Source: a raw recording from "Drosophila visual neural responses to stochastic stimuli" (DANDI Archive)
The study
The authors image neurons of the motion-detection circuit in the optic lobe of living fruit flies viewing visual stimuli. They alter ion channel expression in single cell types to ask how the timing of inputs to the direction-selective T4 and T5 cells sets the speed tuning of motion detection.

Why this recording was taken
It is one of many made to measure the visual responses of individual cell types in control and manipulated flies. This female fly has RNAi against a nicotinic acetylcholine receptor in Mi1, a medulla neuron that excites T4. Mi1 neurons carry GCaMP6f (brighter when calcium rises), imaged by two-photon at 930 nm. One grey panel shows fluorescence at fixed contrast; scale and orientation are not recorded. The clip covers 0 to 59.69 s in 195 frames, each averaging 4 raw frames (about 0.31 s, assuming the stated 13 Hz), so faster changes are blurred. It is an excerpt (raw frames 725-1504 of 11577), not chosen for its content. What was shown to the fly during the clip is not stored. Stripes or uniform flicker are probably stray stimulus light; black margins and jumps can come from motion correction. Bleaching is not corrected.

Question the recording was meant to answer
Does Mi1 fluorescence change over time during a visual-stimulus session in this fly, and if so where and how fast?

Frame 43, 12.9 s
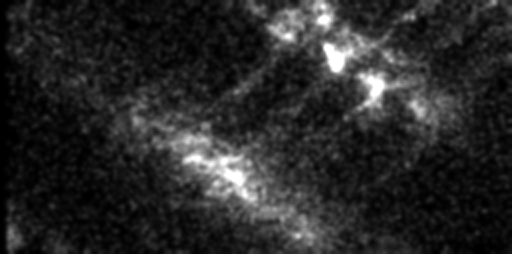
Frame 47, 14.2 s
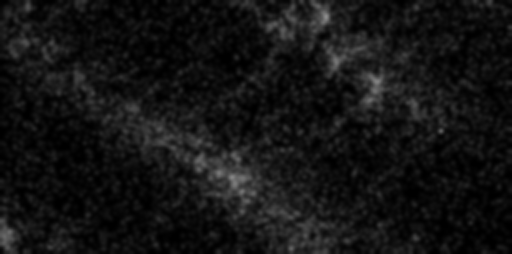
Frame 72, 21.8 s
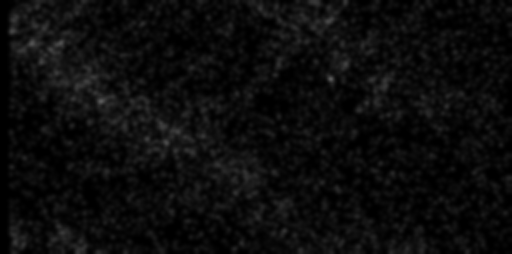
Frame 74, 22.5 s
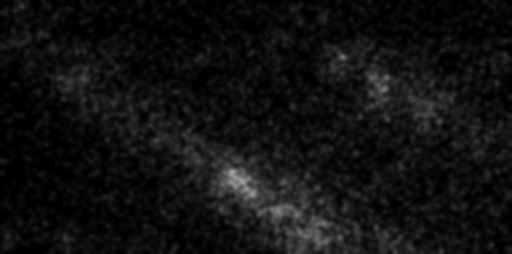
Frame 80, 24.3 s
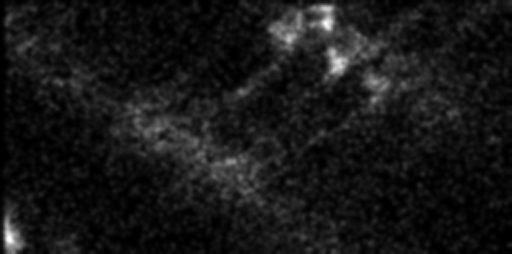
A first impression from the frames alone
The edge structure lags and outlasts both arbor layers and may be a third Mi1 arbor level with slower calcium. The edge structure rises after the arbors in the second surge and is still near maximum when they fall. At 24.3 s it is prominent while the main layer has faded. It joins strongly in the second, third, fourth and seventh surges, like the outer arbors beyond the fork. Known Mi1 anatomy has arbors in M1, M5 and M9-10. A structure beyond the main layer, roughly in line with the interlayer neurites, could be output terminals, in which case dendrites and terminals of the same columns would differ in calcium timing. Layer identity is inference, and truncation by the field margin makes its amplitude unreliable.

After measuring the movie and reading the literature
Edge spot tracks one column, fading slightly later
In one fly, a bright spot cut off by the edge of the picture flashes in step with one particular column of nerve-cell branches and, in the five surges that could be timed, fades on average about a quarter of a second later than that column's brightest branch, but what the spot is remains unknown.

What cannot be tested comes first: this clip cannot show whether the margin spot is a Mi1 terminal. No process is seen reaching it, orientation and stimulus are unknown, and the field cuts it off. None of 5 other movies offers a comparable structure. The source paper could not be read.

The spot itself is real. It lies at the left border and brightens about 14-fold above baseline, like the outer arbors. Motion correction removes or dims it in frames 17 and 75-77, so its onset in surge 3 is lost.

The firmest result is where it belongs. Over 7 surges its size follows the leftmost outer arbor and the left patch of the main layer (both r 0.95, never below 0.94 when one surge is dropped). Correlations with the right side are low but hang on single surges. With the common signal removed, the pixels that vary with it trace one column: two outer arbors, their neurite, and the left main-layer patch. Mi1 is a columnar neuron, so a column-like match is expected. It does not prove the same cell.

Column order explains much of what the first reader saw. In surge 3, activity ends successively from right to left along the main layer, then in the left outer arbor, then in the spot. In surges 4 and 7 two thirds of arbor patches last as long as or longer than the spot. The general claim that it outlasts both layers is therefore wrong in 2 of 5 surges.

A smaller effect remains. The spot falls to half later than arbor o1 in 5 of 5 gradeable surges, by 0.25 s on average, more than any of 28 same-column patches. But the inner strip of the spot outlasts o2, or the neurite, in only 3 of 5. A slow compartment should not obviously be slow only at its clipped side; overlapping processes would be.

Could the recording have made it? Averaging four raw frames affects spot and arbors alike and cannot by itself give a consistent order, but it limits timing to a fraction of 0.31 s. Line scanning can shift the spot against o1 by 0.2 frame in either direction, enough to discount the rise lag, not the mean fall lag. Registration varied in several surges; in surge 6 it was constant and the delay was largest, but that is one event. The clip is one excerpt from one nAChR-RNAi fly, so nothing can be said about genotype.

Nearest opened work compares layers and cell bodies for C2 and C3 and images Mi1, without, in the passages read, an Mi1 decay difference. What is left is a column-locked spot of unknown identity with a slight slow tail: a reason for a z-stack, not a finding about Mi1 outputs.

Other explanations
Probabilities of 1 and 3 concern the slow fall; those of 2 concern identity; they overlap.

1. Recording or processing (about 20% for the whole lag). Registration is uncertain and the spot is clipped. In surges 2, 4 and 7 dx varies (0 to -3, +4 to -3, -6 to +3). Raster scanning samples the spot and o1 0.06 s apart, 0.2 averaged frame; since the picture may be mirrored, this may add to or subtract from the lag, and it could explain the whole rise lag but not the mean fall lag. Against: static tissue in the same columns shows no surge-like change (55-80 units); in surge 6, dx is constant at -1 over frames 170-175 and the fall lag is largest (1.81 frames). That is one surge only.

2. A Mi1 soma (about 20%) or an off-target cell (about 20%). For: near soma-sized, smooth, slower; perhaps beyond the innermost layer; C2 somata lie between medulla and lobula plate. Against: high dF/F and only slight extra filtering are unlike a soma (inference). The column match does not exclude an off-target cell with the same receptive field.

3. A second process or column overlapping at the border (about 30%). For: the slow fall is graded across 16 px. Nothing measured excludes it.

4. Saturation. Display clipping touches at most 4% of pixels in o1 or edge in the frames tabulated, so it is weak; indicator nonlinearity is untested.

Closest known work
Nearest opened: PMC13211874 (passages read). Same: two-photon GCaMP6f imaging of Mi1, and comparison of medulla layers and cell bodies. Different: the layer comparison is for C2 and C3 and is summarised as weaker responses in proximal layers, not slower decay in Mi1.
PMC6079023 (passages read): Mi1 calcium in an M8-10 ROI; no layer comparison in those passages.
PMC7655108 (passages read): Mi1 dendrites in M1 and M5; anatomy.
PMC5435463 (passages read): Mi1 arbours define columns in M9/M10; anatomy.
PMC6664352 (passages read): review, mammalian neurons; calcium decay differs between compartments and is slower in the soma.
Left as new: only one unidentified spot in one fly that fades slightly later than its column. A Mi1 terminal slower than its dendrites would be new relative to these passages, but is not shown.

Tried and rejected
Unregistered traces: rejected, the spot leaves the field in frames 17 and 75-77. Whole-layer averages: rejected, columns differ in timing. Rise lag: dropped, within the 0.2 frame raster uncertainty on average and inconsistent. My first rise times for surge 3 at o1 and the edge: withdrawn, they rest on dimmed frame 77. Margin dimming as the whole cause: not supported by static tissue but still a possible contributor. A null of scaled o1 plus noise: rejects random noise only, not registration error or overlap. Surges 1 and 5: not timed, edge too weak (peaks 50 and 41). The faint neighbour at x 45-75 does not share the signal (r 0.20).

